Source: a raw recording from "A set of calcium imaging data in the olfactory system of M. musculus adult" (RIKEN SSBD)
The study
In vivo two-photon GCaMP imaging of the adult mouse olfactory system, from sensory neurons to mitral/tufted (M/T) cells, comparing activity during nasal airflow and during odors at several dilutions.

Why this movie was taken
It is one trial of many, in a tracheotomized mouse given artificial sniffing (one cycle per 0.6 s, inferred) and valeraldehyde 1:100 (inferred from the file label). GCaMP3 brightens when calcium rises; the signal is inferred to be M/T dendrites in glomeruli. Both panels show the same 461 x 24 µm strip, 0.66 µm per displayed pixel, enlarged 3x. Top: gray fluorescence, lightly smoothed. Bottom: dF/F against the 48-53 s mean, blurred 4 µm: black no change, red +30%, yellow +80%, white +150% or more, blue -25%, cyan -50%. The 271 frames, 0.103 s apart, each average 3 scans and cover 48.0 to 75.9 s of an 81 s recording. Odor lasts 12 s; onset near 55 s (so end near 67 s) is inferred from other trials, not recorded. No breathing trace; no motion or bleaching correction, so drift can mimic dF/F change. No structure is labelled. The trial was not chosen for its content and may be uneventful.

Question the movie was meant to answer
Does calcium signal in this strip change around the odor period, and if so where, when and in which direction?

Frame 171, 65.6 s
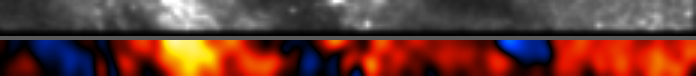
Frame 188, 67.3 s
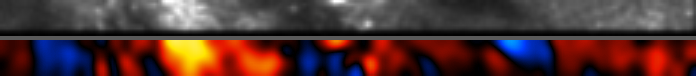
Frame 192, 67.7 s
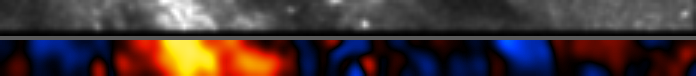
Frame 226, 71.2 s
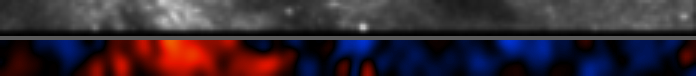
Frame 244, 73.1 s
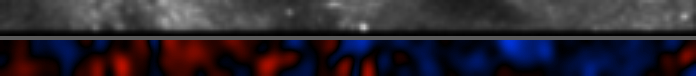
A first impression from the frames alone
One glomerulus peaks after the inferred odor end, just as its neighbours fall silent. Seen: mid-strip and far-end tufts reach baseline by 67.7 s, while the first patch climbs to its largest response of the trial (regional average about +106% at 68.6 s in the notes). It then fades over several seconds in 0.6 s pulses. Notes: two trials with little movement also show a tail, but only near +30-43%. The tail is therefore better supported than the surge, which displacement may inflate. The decay is slower than GCaMP3 decay alone, and its sniff-timed steps suggest the drive is still gated by each sniff. Inference: possible causes are lingering odor on a particular receptor, loss of lateral or presynaptic inhibition when neighbours stop, or persistent M/T firing. Pure persistent firing would need sniff-timed modulation from elsewhere.

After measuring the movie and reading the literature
Glomerulus rebounds and shifts sniff timing after odor
In all four trials of one field in one mouse, when the odor appears to stop and neighbouring spots in the smell centre fall silent, one spot rises again for several seconds, and in the two motion-free trials its pulses clearly move to a different moment of the sniff.

What cannot be tested comes first. There is no odor sensor, breathing trace, sensory-axon signal, blank or other dilution, so the cause stays inferred. The odor end itself is inferred from the neighbours' fall.

The first reader saw one glomerular patch brighten as its neighbours went dark. In 4 of 4 trials its sniff-averaged signal does rise after the neighbours' last pulse, peaking about 1.5 s later: +74% to +122% in this movie, +45% to +94% in movie 13, +31% to +43% and +39% to +52% in movies 11 and 15. It then takes 2.2-3.1 s to halve, against 0.3-0.4 s for the neighbours.

Parts of the wording do not hold. This strip slid about 7 pixels, and the patch was already growing before offset, so its size here is unsafe, although frames matched for sideways shift keep the step. In the two still trials the onset response is larger than the rebound, and the sniff pulses shrink by about half; the mean rises because the valleys fill.

The more telling feature is timing. In the 2 still trials the pulse moves by 139° and 134° of the sniff at offset, about 0.22 s later or equally 0.38 s earlier. Fourteen false boundaries in each move it no more than 15°. In the 2 moving trials the move is 90° and 75°, but drift alone reaches 49° and 47°, so they support it weakly; all four finish at a similar phase (184-200°). In the still trials the jump survives background subtraction and different assumed indicator decays. The mid patch's airflow rhythm is the same before and after the odor within 4°, so the sniff clock did not move; it is displaced 36-46° during odor. Averaging three scans per frame can blur such a jump but not make it.

The best account joins published ideas. Early, strongly driven glomeruli recruit inhibition that suppresses late-sniff input (PMC12236928), and sensitive glomeruli may respond less at high concentration through inhibition (PMC11908152). If some odor or slow input outlasts the stimulus, silencing the neighbours would unmask it. Lingering odor alone, rebound, or exhaled odor remain possible.

The nearest paper opened, PMC13066794, already reports post-odor activity in mitral/tufted glomeruli. What is left as new is a sniff-phase jump in one glomerulus that responds both during and after odor. It is one patch, one mouse, one odor, and the probable source paper could not be read. Imaging axons and dendrites together across dilutions, with odor and airflow recorded, would separate falling concentration from released inhibition.

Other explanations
1. Lingering odor on a sensitive receptor without disinhibition (28%). For: slow, sniff-locked tail. Against: falling concentration alone raises the mean only with a non-monotonic dose response; such glomeruli are reported and that model needs interglomerular inhibition (PMC11908152).
2. Rebound or persistent/cortical drive (15%). For: published OFF responses (PMC13066794). Against: P1 was excited, not suppressed, during odor; a sniff-timed gate is still needed.
3. Exhaled, retronasal or desorbing odor arriving at another phase (8%). Fits the near-antiphase timing; not excluded.
4. Motion, focus, light contamination or averaging creating the whole effect (4%). Against: still trials; background subtraction; each frame averages 3 scans (0.103 s), about 6 frames per cycle, blurring but not displacing phase; no duplicate or spliced frames near offset. Motion does inflate size and blur phase in main and 13.
5. GCaMP3 decay (<1%): neighbours fall by half in 0.3-0.4 s, and decay cannot rise.

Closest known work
Nearest: PMC13066794 (opened by passages): mouse M/T glomerular dendrites show OFF responses for seconds after odor, proposed to reflect release from odor-evoked inhibition. Same: M/T glomerular calcium after odor while ON glomeruli fall. Differs: awake mice, largely separate ON and OFF ensembles; no sniff-phase result in passages read. Left as new: one glomerulus that is both ON and OFF, with a sniff-phase jump at offset.
PMC11908152 (opened by passages): sensitive M/T glomeruli can respond less at high concentration, explained by inhibition. No offset or phase test seen.
PMC8059884 (opened by passages): glutamate input to M/T dendrites may return slowly after offset. No post-offset rise or phase jump seen.
PMC12236928 (opened by passages): early glomeruli recruit inhibition suppressing later-sniff drive. Offset not seen.
PMC3578271 (opened by passages): juxtaglomerular OFF cells 3%, OFF glomerular regions 2%. Same offset calcium rise; different cells.
PMC6397952 (opened by passages): M/T cells sensing concentration change mostly fire less on decrements; opposite sign.
Patterson, Lagier and Carleton 2013 'odor afterimage': not opened, citation only, not returned by search; it could contain more of this.

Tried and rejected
- Motion as sole cause: rejected by still movies 11 and 15 and shift-matched bins; not rejected as a contributor in main and 13.
- Saturation: under 0.07% of gray pixels.
- Global brightness change or bleaching: mid and far end 6-13% below baseline at 74-76 s while P1 rose.
- Light spread from neighbours: subtracting either local background leaves the growth in 4 of 4 and a jump of 128-132° in the still movies (66-84° in main and 13).
- Change of the sniff clock: the mid patch's weak airflow rhythm matches before and after odor within 4° in 4 of 4, but it moves 36-46° between odor and post. My first report called it unchanged; that is true only of baseline versus post. P1's still-trial jump is about three times larger.
- Calcium kinetics: jump unchanged for tau 0.25-0.6 s.
- Arbitrary split: 14 shams per movie are small in 11 and 15, up to 49° in main and 47° in 13.
- Separate OFF structure: maps correlate 0.94; small spots at x 272 and x 50 also rise after offset, too small to interpret.
- First registration script failed and was rerun.

